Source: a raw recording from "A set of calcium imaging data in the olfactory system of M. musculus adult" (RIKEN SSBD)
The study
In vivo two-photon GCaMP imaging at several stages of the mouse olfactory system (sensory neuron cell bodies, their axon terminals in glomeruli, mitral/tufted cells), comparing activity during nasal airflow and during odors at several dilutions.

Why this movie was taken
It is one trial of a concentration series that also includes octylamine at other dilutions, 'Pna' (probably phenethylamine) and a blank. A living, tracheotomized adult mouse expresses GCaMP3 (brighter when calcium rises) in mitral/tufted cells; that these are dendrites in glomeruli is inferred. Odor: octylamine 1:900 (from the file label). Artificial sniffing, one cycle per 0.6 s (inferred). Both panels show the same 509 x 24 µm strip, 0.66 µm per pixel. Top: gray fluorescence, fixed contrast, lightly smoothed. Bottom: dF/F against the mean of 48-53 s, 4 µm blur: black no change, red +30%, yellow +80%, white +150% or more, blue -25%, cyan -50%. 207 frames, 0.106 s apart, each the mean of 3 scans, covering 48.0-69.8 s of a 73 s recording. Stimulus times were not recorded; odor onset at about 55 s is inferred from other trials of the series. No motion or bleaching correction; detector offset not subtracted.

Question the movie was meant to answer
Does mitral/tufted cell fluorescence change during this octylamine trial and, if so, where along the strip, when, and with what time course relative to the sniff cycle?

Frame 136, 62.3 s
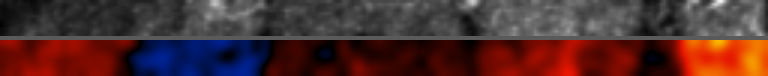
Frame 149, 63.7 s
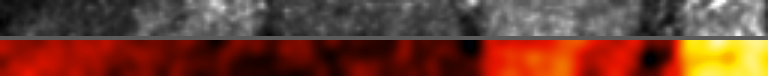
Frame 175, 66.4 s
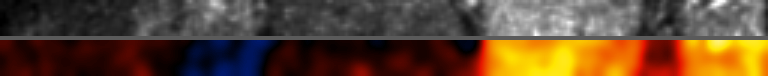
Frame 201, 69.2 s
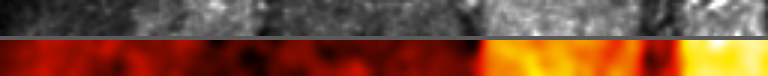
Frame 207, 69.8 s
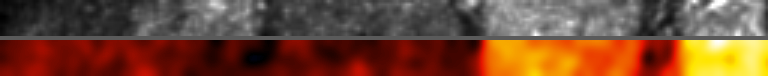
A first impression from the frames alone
The sniff ripple vanishes during suppression, then returns in opposite phase to every neighbour. Seen: before the odor these tufts lag the others by only 0.05-0.1 s. Their ripple falls under 1% during suppression. From about 62 s they crest in each trough of the others, cycle after cycle, by 4-5%, including 69.4-69.7 s. Known: mitral and tufted cells can occupy opposed sniff phases, and inhibition can delay mitral firing. Inference: a tonically excited glomerulus may be carved by rhythmic inhibition from sniff-driven neighbours, so that its ripple is an inverted copy of their activity. Alternatively its receptor input is late, or exhalation-linked. A phase flip within one trial in the same tufts would make phase a product of network state rather than a fixed glomerular property.

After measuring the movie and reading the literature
Late odor response shifts sniff timing in glomeruli
In one trial of one mouse smelling octylamine at 1:900, one stretch of olfactory-bulb tissue lost its sniff-by-sniff rhythm while suppressed and then pulsed almost exactly out of step with five other sampled regions in 12 of 12 sniffs; the cause is untested.

What is missing comes first. No recording of receptor input or interneurons from this territory, no airflow trace, no change of sniff rate and no repeat of octylamine 1:900 was available, so the cause is untested and the finding rests on one trial of one mouse. The test of neighbour inhibition that could be run, whether deeper neighbour ripples go with deeper tuft ripples, gave no support in 8 of 8 pairs and one negative correlation, with little power.

Mitral and tufted cells follow nasal airflow even without odor. Before odor the tufts ripple at 1.67 Hz and lag the middle glomerulus by about 50 degrees. After octylamine arrives at about 55 s they darken to about 0.8 of rest and their ripple falls to about 1%. From about 60 s they brighten to more than twice rest, and the ripple is opposed to 5 of 5 sampled regions in 12 of 12 cycles, 156 degrees behind the middle (95% 150-162). So the observation is confirmed, with limits: on a fixed clock the tufts moved about 110 degrees (0.18 s), not 180, and most of the epoch follows the inferred odor offset.

Averaging and processing do not explain it. Three-scan averaging leaves 5.7 samples per cycle, and a synthetic in-phase ripple on the same rise came back in phase. Lateral motion was nil, although small vertical shifts are under-measured and axial motion is untested. Crosstalk fails because octylamine 1:8100 has the same right-end ripple without inversion.

The late shift is absent in 4 of 4 other movies (28-54 degrees). Strong neighbour ripple alone (1:8100) and excitation alone (Pna 1:300, 1.6 times rest) do not produce it.

Several results cut against a dramatic reading. In the blank the tufts oppose the weakly rippling right end in 12 of 12 cycles, so opposition between neighbours is not unique to odor. Other regions also change phase during odor. T1 is already opposed while its mean is 0.84 of rest, and its trough leads the neighbours' crest by about 30 ms; both fit poorly with tonic activity carved by neighbours.

A delayed odor input with later sniff timing is my preferred account, inferred only. Odor-shifted sniff phase is known: PMC7378796 shows excitation advancing putative mitral cells. What is left is a large delay after a silent interval within one trial. The probable source, Iwata et al. 2017, is titled for phase coding and could not be opened.

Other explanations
1. Tonic excitation carved by neighbours' rhythmic inhibition, the reader's reading (about 22%). For: near antiphase to 5 of 5 regions. Against: tuft trough comes about 19 deg (30 ms) before the neighbours' mean crest (lag 161), though residual in-phase signal could cause that; opposed phase already appears in T1 around 59.2-61 s at mean 0.84 of rest; no positive cycle-by-cycle covariation (0 of 8 pairs significant and positive, a check, low power); Pna 1:300 excited tufts beside a rippling right end do not invert, but fewer neighbours were strongly active.

2. Trial-to-trial or state-dependent variation of sniff phase unrelated to this odor strength (about 10%). For: one trial only; the right end's weak resting phase differs by about 110 deg between trials. Against: the tufts' own resting lag is stable, 30-48 deg for T1 in 5 of 5 trials.

3. Sniff-locked motion (about 4%). Against: lateral shift at sniff frequency in the tuft region 0.002±0.003 px; the check recovered a 0.3 px x-shift but only 0.08 of a 0.2 px y-shift, so small y-motion is under-measured. Axial motion is untested; uniform phase speaks against it. The dark gap ripples in step with neighbours, but could be scattered light from the right end.

4. Crosstalk from the bright right end (about 1%): same absolute right ripple in 1:8100 without inversion.

5. Indicator saturation or kinetics (about 2%): cannot invert a ripple; Pna 1:300 at 1.6x rest shows no lag.

6. Display, averaging, detrending (about 1%): frames average 3 scans, leaving 5.7 samples per cycle, no duplicates. A synthetic in-phase 48 deg ripple on the same slow rise came back at 47 deg, and the rise alone gave 0.04%. Smoothing makes pixels non-independent, so '100% of pixels' is not a sample size.

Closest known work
Nearest opened: PMC7378796. Same: odor shifts sniff-locked timing in putative mitral cells; baseline phase differs by cell type. Differs: excitation advances spikes (269 to 207 ms); here a territory's calcium ripple is delayed about 0.18 s. What is left as new: a delay to near antiphase after a silent interval, in one territory within one trial.

PMC8059884 (opened): glutamate and calcium at mitral/tufted dendrites; facilitating rises, prolonged activity after offset, and calcium suppression matched by suppressed glutamate, which favours input over lateral inhibition. No within-trial inversion in the passages read.
PMC6597857 (opened): odor-specific inhalation dynamics and occasional inhalation-linked suppression, including in sensory inputs; slow single inhalations; no inversion in the passages read.
PMC10957668 (opened): mitral and tufted cells fire at different respiratory phases.
PMC8578712 and PMC3610170 (opened): no matches for the phase terms searched.
Iwata et al. 2017: not opened, no PMC id found; probable source.

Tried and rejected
Crosstalk, lateral motion (y under-measured; first attempt failed on a software argument), intensity scale and offset, duplicate frames, ramp or detrending producing the lag. Neighbours moving instead of the tufts: rejected for the late window. General post-odor effect: absent from 3 of 3 other odor trials. The four-neighbour reference of a check gives the weak right end equal weight, so for the other trials its 15-55 deg lags are replaced by lags to the middle, 28-54 deg. Neighbour-inhibition covariation: no support, low power. Another 1:900 or a 1:300 octylamine trial: not available.

